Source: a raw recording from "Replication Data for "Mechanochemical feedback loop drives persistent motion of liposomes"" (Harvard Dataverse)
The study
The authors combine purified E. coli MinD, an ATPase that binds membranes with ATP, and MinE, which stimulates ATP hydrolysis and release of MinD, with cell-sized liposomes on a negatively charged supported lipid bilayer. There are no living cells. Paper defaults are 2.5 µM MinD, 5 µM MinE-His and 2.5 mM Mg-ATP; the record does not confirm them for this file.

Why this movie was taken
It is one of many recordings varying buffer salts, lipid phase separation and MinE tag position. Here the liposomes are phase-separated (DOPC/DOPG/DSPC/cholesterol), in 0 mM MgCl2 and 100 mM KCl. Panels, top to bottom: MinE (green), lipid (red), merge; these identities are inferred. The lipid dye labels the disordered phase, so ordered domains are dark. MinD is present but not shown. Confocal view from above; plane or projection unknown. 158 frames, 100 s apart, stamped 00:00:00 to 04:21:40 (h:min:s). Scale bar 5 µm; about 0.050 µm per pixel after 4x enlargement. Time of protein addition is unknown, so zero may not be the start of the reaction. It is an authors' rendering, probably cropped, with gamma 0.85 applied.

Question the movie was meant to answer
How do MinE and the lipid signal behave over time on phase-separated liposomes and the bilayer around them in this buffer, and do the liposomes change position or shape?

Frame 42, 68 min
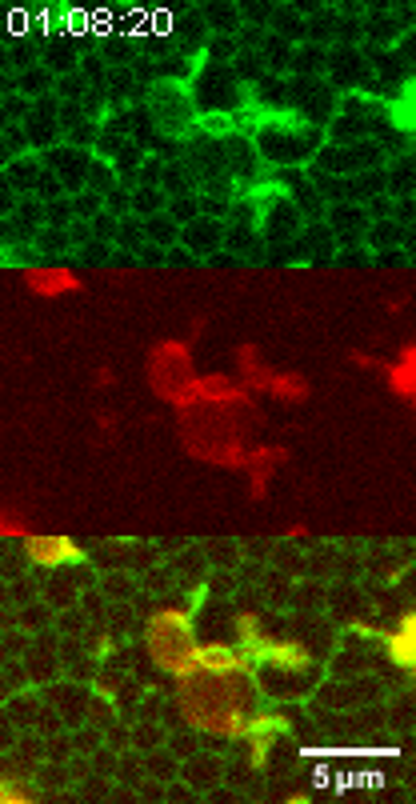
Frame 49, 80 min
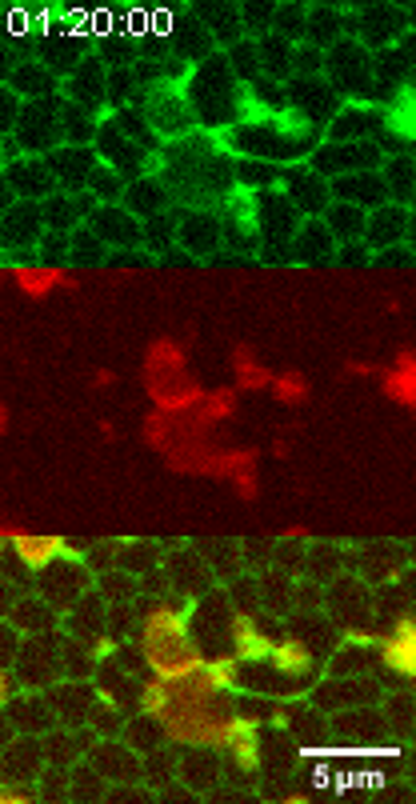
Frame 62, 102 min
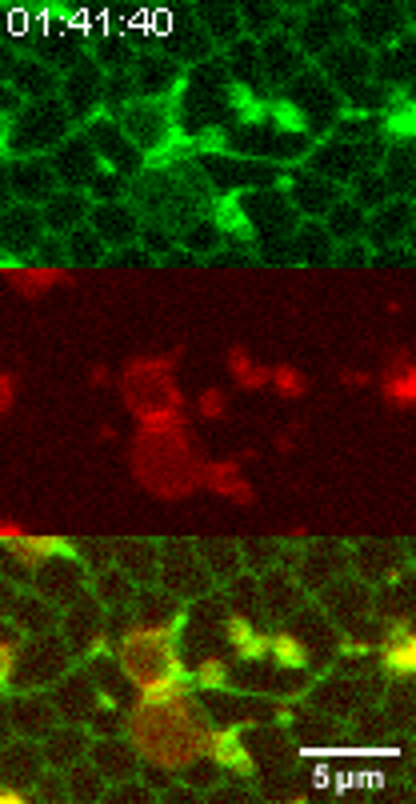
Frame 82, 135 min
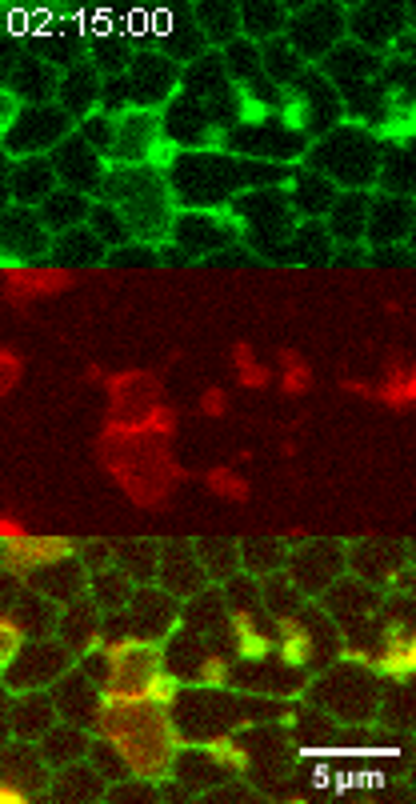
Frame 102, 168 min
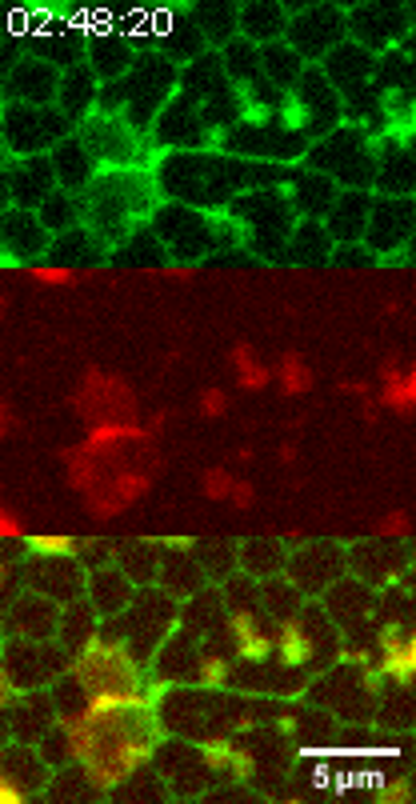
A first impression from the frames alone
A stationary strand remnant seems to capture the vesicle contact and become the knot where the retreat stops. Frames: a short MinE-rich dash, left where the left strand's junction used to be, stays in place to within roughly 0.3 µm by eye from about 68 to 127 min. When the vesicle pair reaches it (133-168 min), the free end of the MinE band along their contact sits at that same place. By about 193 min the new trailing-edge knot sits there too, roughly 2.5-3 µm from the earlier knot at the strand junction. The pair stops retreating soon afterwards, with the knot held near this place. Faint lipid bodies were seen at the old junction earlier, so a membrane remnant is plausible. Inference: a MinE-coated remnant fixed to the bilayer snags passing vesicles, sets where their contact lies and halts them. This weakens the note that treated the 130 and 190 min knots as one repeating sequence, because they form at different bilayer sites. Chance overlap is possible, as this is one site.

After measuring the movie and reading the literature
Fixed membrane speck lies where vesicle's rear stopped
In one movie a tiny fixed speck of membrane and MinE lies where the rear of a creeping vesicle pair came to rest, but the pair first slid over it and sped up, and nothing here shows that the speck stopped it.

The test this claim needs, many vesicles meeting specks compared with random places, or removal of a speck, cannot be done on these files. What follows is one event in one run, so cause is untested.

Seen: a MinE-rich dash at an old strand junction stays in place from 82 to 128 min to about 0.15 um, with drift under 0.1 um, and the MinE maximum remains there afterwards. It carries lipid for most of the time. The leading end of the vesicle contact is close to it at about 140-165 min, but creeps through and runs about 2 um beyond, and the pair speeds up from 28 to 65 nm/min. So the dash did not stop it then. The upper vesicle's front did linger near a second speck. Later the contact's trailing end rests within about 0.4 um of the dash from 182 to 262 min, while the body moves on about another micrometre. The strands seem to converge 0.7-1.1 um away (by eye). The first knot formed where neither MinE spot nor lipid was seen up to 42 min, so a knot may not need a remnant.

Other vesicles: rear resting at a speck occurs in 1 of 3 vesicles or pairs measured in this run. In 3838-7 a vesicle draws a stalk towards a fixed speck and releases it. In 3838-4 the rear was about 2 um from any speck as it slowed, yet 3-4 lipid specks lay under it, against 0-2 earlier. It is therefore not a clean control.

Is the stop run-wide? Two of three break at 198-201 min; the third, in 3838-7, breaks at 177 min and is in contact with another vesicle. The bilayer network had already become stable before 200 min, and the pair had been as slow at 110-155 min. My earlier claim of a three-way synchronous stop is withdrawn; its zero speeds in 3838-7 were a tracking fault. A shared slowdown remains the leading reading at about 45%, with specks, strand tension and chance or other obstacles behind it.

Could processing produce this? The movies are cropped, gamma-adjusted renderings of unknown plane. That would not create the fixed position, but a speck under a vesicle and a contact above it could merge in view, and intensities are not linear.

The nearest paper that I opened, PMC7986748, already has fixed protein-lipid aggregates holding Min-coated membrane. Left as possibly new is a migrating vesicle passing over one with its rear resting there, seen once. The source paper could not be read, and its record does not mention it. Next: z-stacks, more encounters and speck ablation.

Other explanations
1) Specks hold or brake the vesicles: about 25%. For: main rear coincidence; and 3838-4, which I first counted as a speck-free control, is not one: 3-4 pre-existing lipid specks lay under it from 192 min against 0-2 earlier. Against: its rear was not at a speck while it slowed, the pair sped up after arriving, and the 3838-7 vesicle let go. 2) Trailing strand tension: about 15%. For: strands converge on the rear. Against: similar strands trail moving vesicles. 3) Chance overlap or other obstacles: about 15%; two lipid-bearing specks lay just ahead of the pair, and the site was picked after the outcome. 4) Drift: excluded as the cause of the fixed position. Unknown plane or projection could make a speck beneath and a contact above seem joined: not excluded.

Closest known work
PMC7986748 (opened, passages): MinDE on flat vesicles and tubes over a supported bilayer; protein-lipid aggregates suspend tubes, serve as fiducial markers and act as pillars; adhesion prevents relaxation. Same: fixed Min-coated membrane bodies that hold membrane. Left as new: a migrating vesicle contact sliding over such a body, its rear resting there (one event), and a brief stalk with release (one event). PMC6823393 (not opened): Min proteins deform liposomes. PMC7617726 (not opened): migrasomes on retraction fibres, an analogy only.

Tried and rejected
My first report said three vesicles stop together and the other two show no speck at the rear. Rechecking changed this. The 3838-7 speeds of 0 nm/min at 230-260 min were a tracker that had stuck; a disk tracker gives 46 and 16 nm/min from 220 and 235 min, though it jitters on the ring-shaped vesicle, so late speeds there are unreliable. Its break is at 177 min. 3838-4 was segmented again: 15 min net speeds 125, 202, 57, 60, 29, 13 nm/min from 160, 175, 190, 205, 220, 235 min, agreeing on late slowing. 3838-4 has specks under it. Earlier failures: a slicing error (redone), wrong start for 3838-7. Rejected: drift; the dash's lipid faking the contact end; slowing of the pair's centroid on meeting the dash (27 before, 28 during). No MinE spot or lipid was found at the first knot to 42 min. Not possible: excess of stops at specks over chance, since only one rear stop exists.

